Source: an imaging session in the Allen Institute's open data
# A motor cortex neuron earns water with bursts it already made at rest

Before the task began, one excitatory neuron in the upper layers of this mouse's motor cortex was already bursting about four times a minute, in loose company with seven other cells. Its activity was then used to drive a water port. It won from the first trial, faltered when the rule was made harder, and recovered within two minutes. Its bursts were no larger than at rest. They now came twice as often, and mostly while the mouse was waiting for water.

Several cells around it changed far more. Three that had been busy at rest fell almost silent for the whole task. Ten that had barely been active came on, most of them as licking began. Even the neuron's seven partners proved unsteady, joining it for a run of trials and then dropping out. The burst recurred, as the task demands, in a circuit whose active membership kept changing.

## The circuit and the task

Layer 2/3 of primary motor cortex combines sensory, thalamic and frontal input and passes it to the deeper layers that command movement. A brain-computer interface makes one of its cells, the conditioned neuron, directly responsible for reward. In published work on this task, the cell is chosen from among the most active, and mice raise its activity within tens of trials while most surrounding cells change little (Daie and colleagues, bioRxiv, 2026).

Here 22 hand-picked cells, about 125 micrometres deep, were imaged 19 times a second in a head-fixed, nine-month-old male mouse whose earlier training is unknown. Its excitatory neurons made the calcium indicator GCaMP6s, which brightens with firing and fades slowly. Activity is given as percent above each cell's baseline fluorescence. A transient is a distinct peak at least 50% above baseline, and the conditioned neuron's transients are called bursts.

After nearly four minutes of rest, trials began. On each, the port withdrew and a sound cue played. Whenever the conditioned neuron exceeded a threshold, the port stepped closer, faster for stronger activity. The threshold was set from the neuron's resting activity, so bursts of resting size moved the port by design. Nine steps, about 6 millimetres, within ten seconds made water available to the next lick. The next trial waited for the neuron to be quiet and usually began 4.3 seconds after reward.

Eleven trials used an easy rule. After a minute's pause the threshold was raised and the gain cut by 43% for another 89 trials. Task numbers below refer to this harder block unless stated. All measurements come from this one session, and the mechanisms offered are interpretations.

## 1. Starting the task changes which cells are active

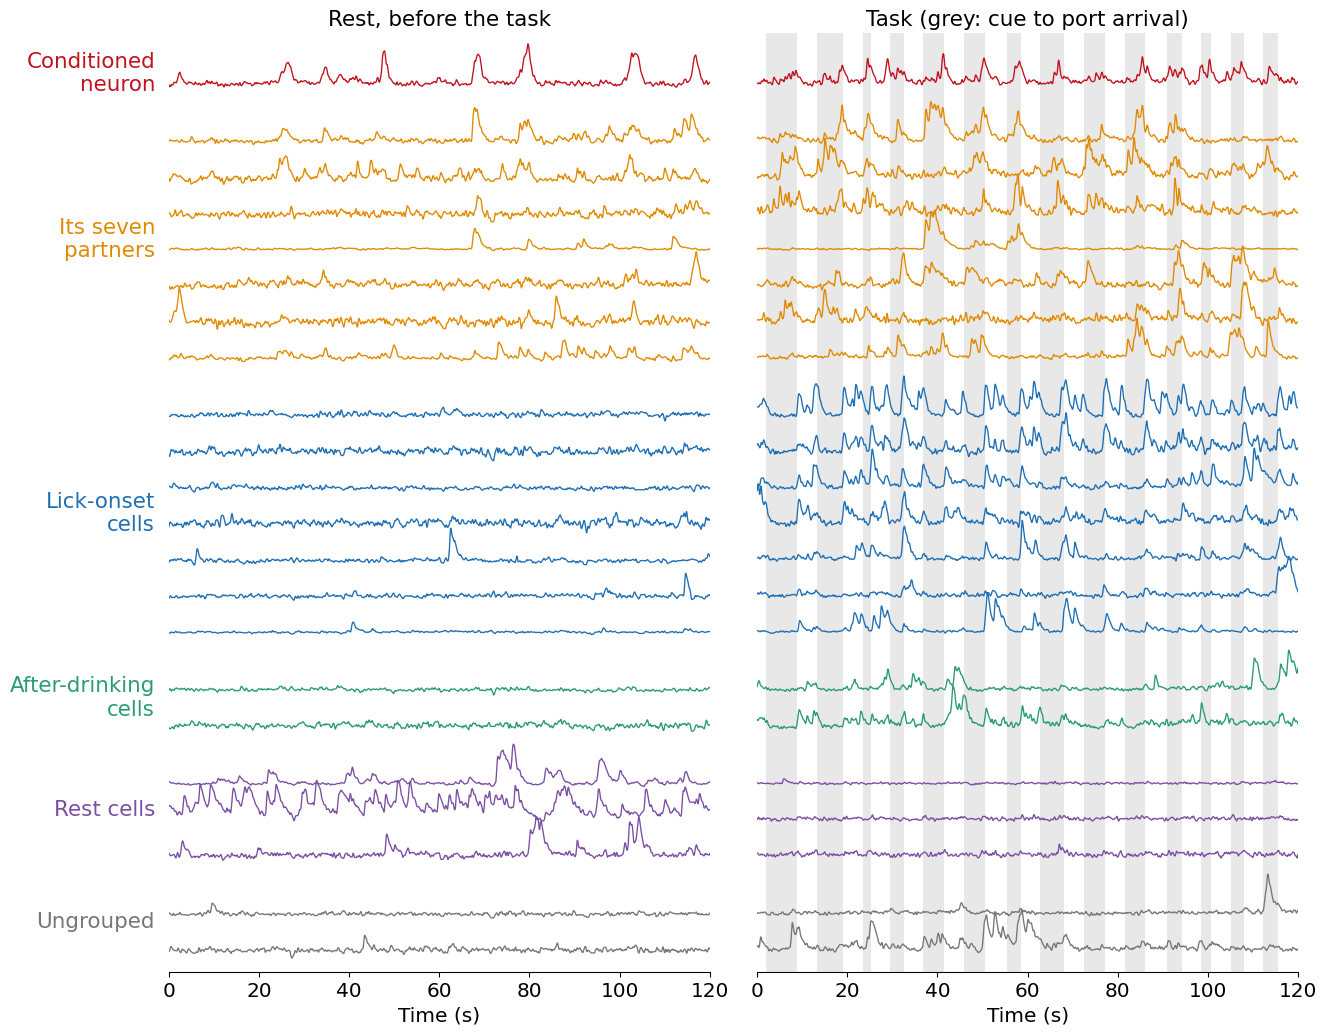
The figure shows two minutes of rest and two of the task, with each cell on the same scale in both. Three cells, the rest cells, produced 98 transients in under four minutes of rest and only nine in almost fifteen minutes of easy and hard trials. That is a fall from 8.7 to 0.2 per cell per minute. One had been active for 89% of the rest period, and another had reached 720% above baseline. They did not resume in the pauses between trials, and no later rest was recorded to show whether they return.

Other cells did the reverse. Seven lick-onset cells went from 0.5 to 7.2 transients per minute. Two after-drinking cells went from none to 7.0, and one ungrouped cell from 0.3 to 4.9. The conditioned neuron's partners were the only group well represented in both states, averaging 3.5 per minute at rest and 4.6 in the task.

The rest cells are unlikely to have drifted out of focus. Typical imaging depth differed by less than a micrometre between the two periods. The two that were quiet often enough at rest to show a baseline kept it to within about 2%, and both still gave a rare, clear transient during the task.

The cells switched on are probably explained by what the mouse was doing, since licking became part of nearly every trial. The silencing is more surprising because it spans waiting, drinking and pausing alike. It suggests a sustained change of state, perhaps steady inhibition or the loss of an input that is present only in idleness. Because the cells were hand-picked, three in 22 is no estimate of how common such cells are.

## 2. The conditioned neuron's ensemble existed before the first trial

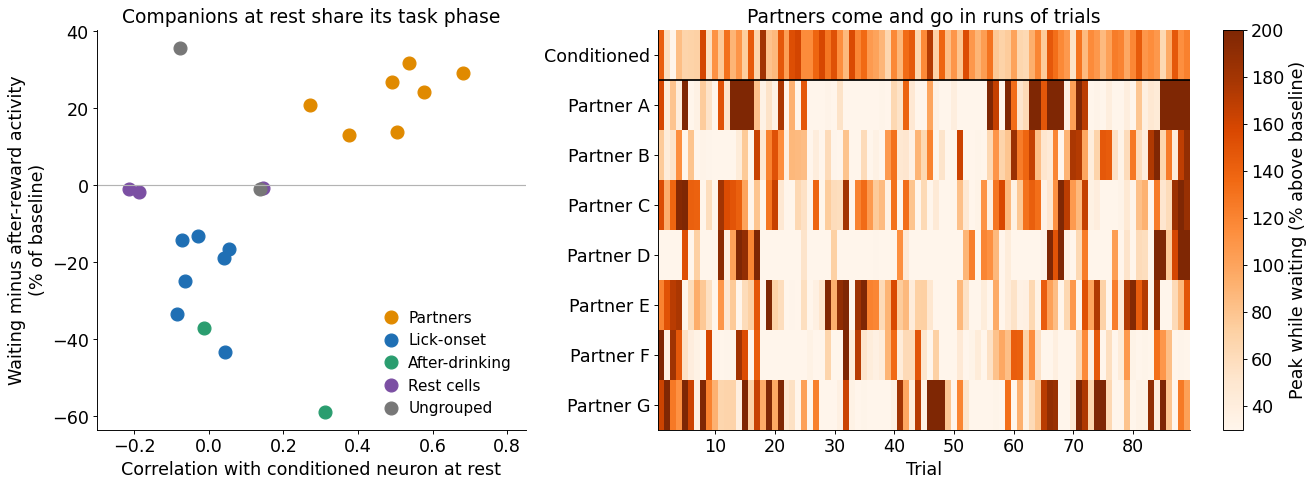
The seven partners are defined by their activity in the task, where they grouped with the conditioned neuron in both the first and second halves. All seven preferred the wait between cue and reward. They averaged 37% above baseline then, and had fallen to 14% two seconds after reward.

The earlier rest period gives an independent test of whether the task created this group. At rest the conditioned neuron's correlation with those seven cells already averaged 0.49, on a scale where 1 means identical time courses. With the other fourteen it averaged zero. Sliding its trace out of register never gave more than 0.15. The partners were seven of its eight closest companions at rest, and allowing for brain motion and shared background light left the correlation at 0.45.

The match has exceptions, visible in the left panel. The cell with the strongest preference for waiting was unrelated to the conditioned neuron at rest. One after-drinking cell was modestly correlated with it, although that cell had no transients at rest.

The likely explanation is a shared input or mutual connections that the task puts to use. Other interface studies find that rapid learning largely preserves existing correlations (reviewed by Daie and colleagues). The ensemble could belong to a small movement or change of posture that the mouse makes occasionally at rest and repeats to earn water. It could also have been shaped on earlier days. This session cannot tell these apart.

## 3. The partners come and go

The ensemble did not tighten once it began to pay. The conditioned neuron's correlation with its partners was 0.27 in the task, lower than at rest. Each partner was clearly active in only 23 to 44% of the 104 bursts after the tenth trial, and participation had been patchy at rest too. A typical burst had two or three partners, and 17 had none, although weaker firing would escape this count. The number joining in was barely related to the size of the burst (correlation 0.2 at most).

Participation came in runs, shown in the right panel above. Partner A, the clearest case, was strongly active on just 2 of 30 consecutive trials, then on 13 of the next 17. Across partners, activity during one wait predicted activity during the next with a correlation of 0.33, well beyond shuffled trial orders. This persistence halved after two to three trials and was gone by six, a little under a minute.

Some of it may be mundane. Allowing for brain motion, background light and trial length reduced the correlation to 0.21, and weaker persistence appeared in the lick-onset cells too. But imaging depth barely differed between partner A's quiet and active spells. The partners did not alternate with one another. Their strong trials tended to coincide, though only loosely (mean correlation 0.22).

The conditioned neuron showed no such runs. Its steadiness is partly enforced, because a trial normally continues until it bursts. Even so, it delivered trial after trial with changing company, so its burst does not seem to need a large response from any one of these seven cells. One guess is that the mouse drifts among several movements or internal strategies that all excite this neuron. Another is that each partner's excitability wanders over tens of seconds.

## 4. Success comes from more frequent bursts of ordinary size

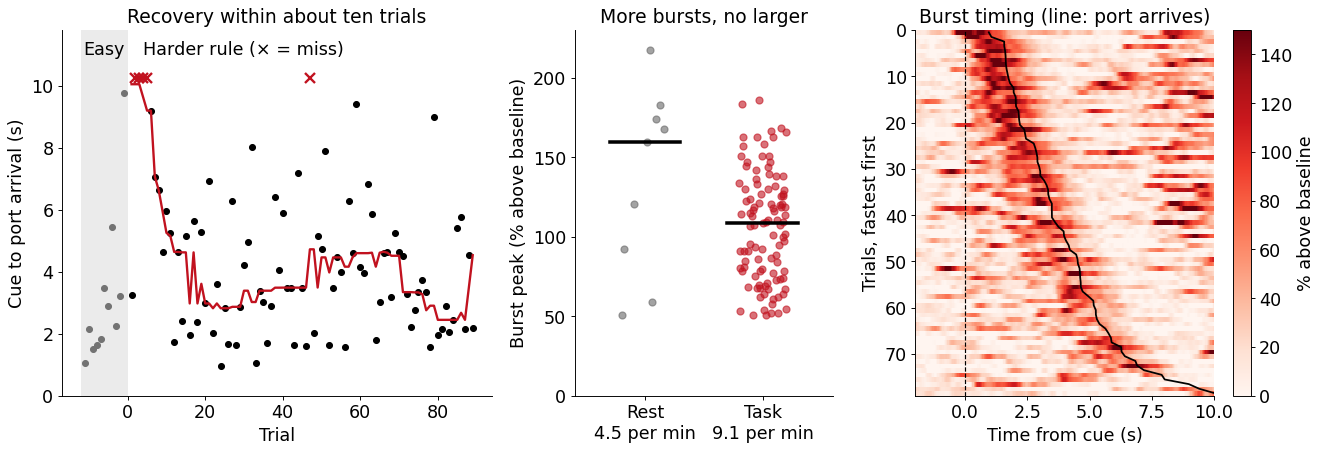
The mouse won all eleven easy trials, with a median of 2.2 seconds from cue to port arrival. Under the harder rule it won the first trial, missed four in a row, and recovered. The first ten hard trials took a median of 8.1 seconds. Of the remaining 79 it won 78, at a median of 3.5 seconds, with no further trend.

The conditioned neuron's mean activity rose from 21% above baseline in the first ten trials to 38% in the next thirty, as faster trials require. Its ten bursts in those first trials were both rarer and smaller than later ones, at about five per minute and a median peak of 77%. Relative to each cell's variability, its rise was the largest among the 22. Its partners stayed level over the same trials, at 26% and 24%, and reached 31% later. The biggest change of all, however, was a fall, with one ungrouped cell losing two thirds of its activity.

The bursts did not outgrow those of rest. In the last two minutes of rest, when its outline in the image matched that used in the task, the neuron made 4.5 per minute, with a median peak of 160% above baseline. After the tenth trial it made 9.1 per minute, with a median peak of 109%. Bursts lasted about one and a half seconds in both states. With only nine resting bursts to compare, the apparent shrinkage is uncertain, but no task burst matched the largest resting one.

Spacing mattered a good deal. Total activity above the port's threshold was only about a quarter greater in the task than at rest. Yet resting activity, replayed through the harder rule, would have won only 53% of trials, because it left gaps of up to 24 seconds. Task activity replayed from random starting times would have won 87%, in a median of 5.8 seconds. Replayed from the real cues it won 91%, in 3.8 seconds, slightly worse than the mouse actually did.

The simplest mechanism is that the brain triggers an existing event more often. How much of this was new learning is less clear. The easy trials were already slowing, from a median of 1.6 seconds in the first five to 3.3 in the last six, and the final one took 9.8. The neuron's mean activity in them, 28%, lay between its low point and its later level. Part of the recovery may be a return of engagement after a lapse.

## 5. Trial start opens a window in which a burst becomes likely

The start of a trial tipped the circuit quickly. Within about half a second of the cue, the nine cells that preferred waiting rose by an average of 13 percentage points, while the lick-onset and after-drinking cells fell by 19. The sound and the withdrawal of the port came almost together, so either could be the trigger.

The decisive burst kept no fixed schedule, as the right panel above shows. It began a median of 1.8 seconds after the cue, with the middle 80% of trials spread from 0.3 to 4.9 seconds. Once it came, the port moved fast, taking two thirds of its steps in the last 1.5 seconds. The partners' activity just before the cue did not predict how long the trial would take (correlation 0.09).

What depended on the phase of the trial was the chance of a burst. Bursts began at 16 per minute during the wait, 0.9 per minute in the first 2.5 seconds of drinking, and 4.9 per minute in the pause that followed. Only three began during drinking, where about 29 would be expected from unrelated timing.

Drinking nearly always follows a burst, but recovery from that burst is unlikely to be the whole explanation. One to three seconds after a burst, new ones began at 12 per minute if the mouse was waiting and about one per minute if it was drinking, although bursts followed by waiting tended to be smaller. This looks like a gate, with the waiting state bringing the ensemble near threshold and a variable further push setting off the burst. Drinking may close the gate through inhibition or by removing that drive.

## 6. Lick-onset cells come on when the port is almost in reach

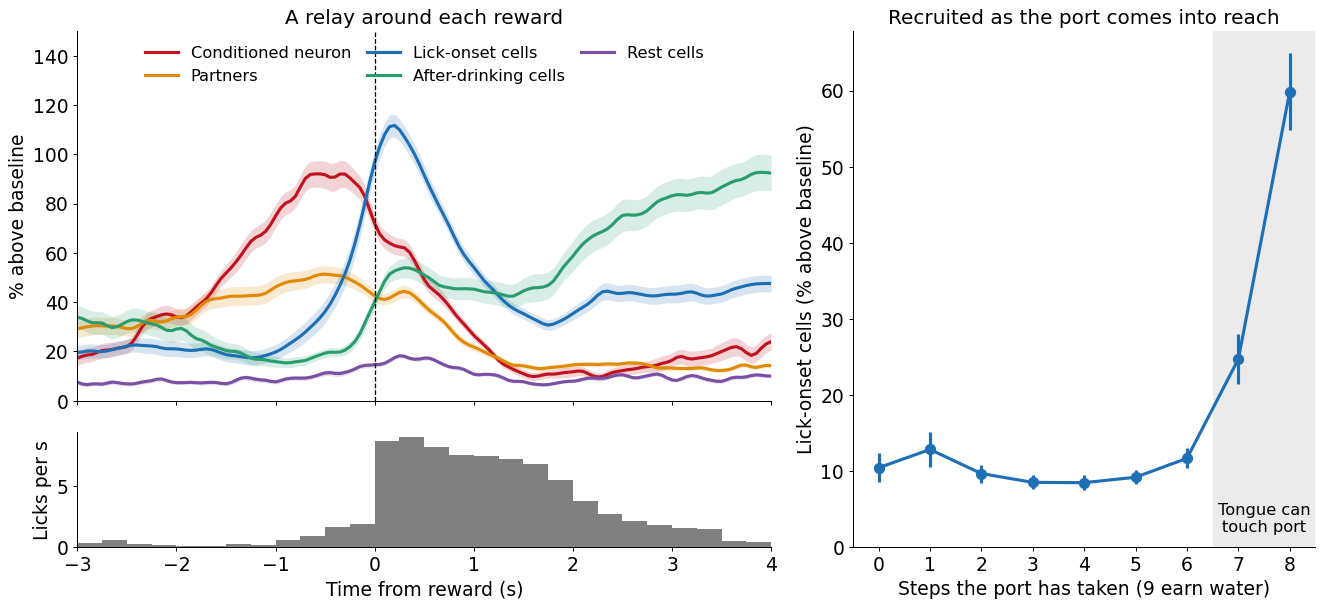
Each reward was surrounded by a relay. The conditioned neuron peaked about half a second before the water, as the task requires. The seven lick-onset cells then took over, rising on 82 of 84 rewarded trials. They were the most tightly coordinated group, with a mean correlation of 0.53 between members and almost none (0.04) with the conditioned neuron's ensemble.

They did not need water to start. On the 36 trials where the first touch of the tongue was also the rewarded one, they began rising about 0.2 seconds before contact and peaked about 0.3 seconds after it. Nor did they follow the lick rate. Their signal fell from 105% in the first half second of drinking to 43% a second later, while the tongue was still making seven licks per second.

Their recruitment depended sharply on where the port was. Once activity from the previous trial had faded, they stayed near 10% above baseline through its first six steps. They rose to 25% at the seventh step and 60% at the eighth, where the tongue could first make contact. Elapsed time does not explain this. Even five to ten seconds into a trial, they sat at 10% if the port was far and 70% if it was near. The conditioned neuron's resting bursts did not recruit them, so the relay probably runs through the outside world, by way of the approaching port.

Their two largest responses came on failures. On two of the early misses the port stalled one step short, and the mouse licked at it without reward. The group reached about 330% above baseline, more than three times its usual peak at reward, with one cell passing 1,000%. Both times the brain shifted about 4 micrometres in depth, hinting at a vigorous movement. On successful trials too, the longer the port lingered over its last two steps, the larger the response (correlation 0.52).

These cells may therefore be concerned with aiming or stretching the tongue toward a target, and much less with rhythmic drinking, which brainstem circuits are generally thought to sustain. That remains an inference, because licks that missed the port went undetected and other movements could contribute. So could touch, since in the published apparatus a pole on the port signals its approach to the whiskers. Artefacts are an unlikely source. Brain motion, sampled about once a second, accounted for at most 21% of any cell's variance, and the silent rest cells rose by only about 10 points at reward.

## 7. Two cells fill the gap after drinking

The main bout of licking ended a median of 2.2 seconds after reward, and the two after-drinking cells were most active beyond that point. One was tied to the end of the bout itself. It rose from 58% to 113% above baseline across the last lick, nearly twice the rise expected from time since reward alone. The other climbed more gradually and was only weakly tied to the last lick.

They averaged 91% and 77% just before the next cue, then fell to about 20% within two seconds. Only the gradual cell's fall was clearly tied to trial start, coming later when the pause ran long. The bout-end cell began fading almost a second before the cue. The lick-onset cells also held a moderate level during this pause, when the port was still near and occasional licks continued.

The two cells may accompany swallowing, mouth movements or a resetting of posture. The gradual cell's shutdown resembles a finding in another task, where a whisker cue briefly suppresses orofacial cortex and helps prevent premature licking (Esmaeili and colleagues, Neuron, 2021), though here the port's withdrawal may simply end a movement. The pause between trials is thus an active state of its own, with the rest cells still silent.

## What remains open

In this small sample the circuit worked on three time scales. The move from rest to task brought a change of active cells that lasted a quarter of an hour. Over tens of seconds, different partners joined the conditioned neuron. Within a trial, activity passed from waiting cells to lick-onset cells to after-drinking cells.

The main unknown is what sets off the burst. No pupil, body-movement or cell-position measurements were available, so arousal and covert movement remain candidates, and it is not known whether the partners are close neighbours. If the same small movement accompanies the resting and the rewarded bursts, the mouse solved the task by repeating something it already did.

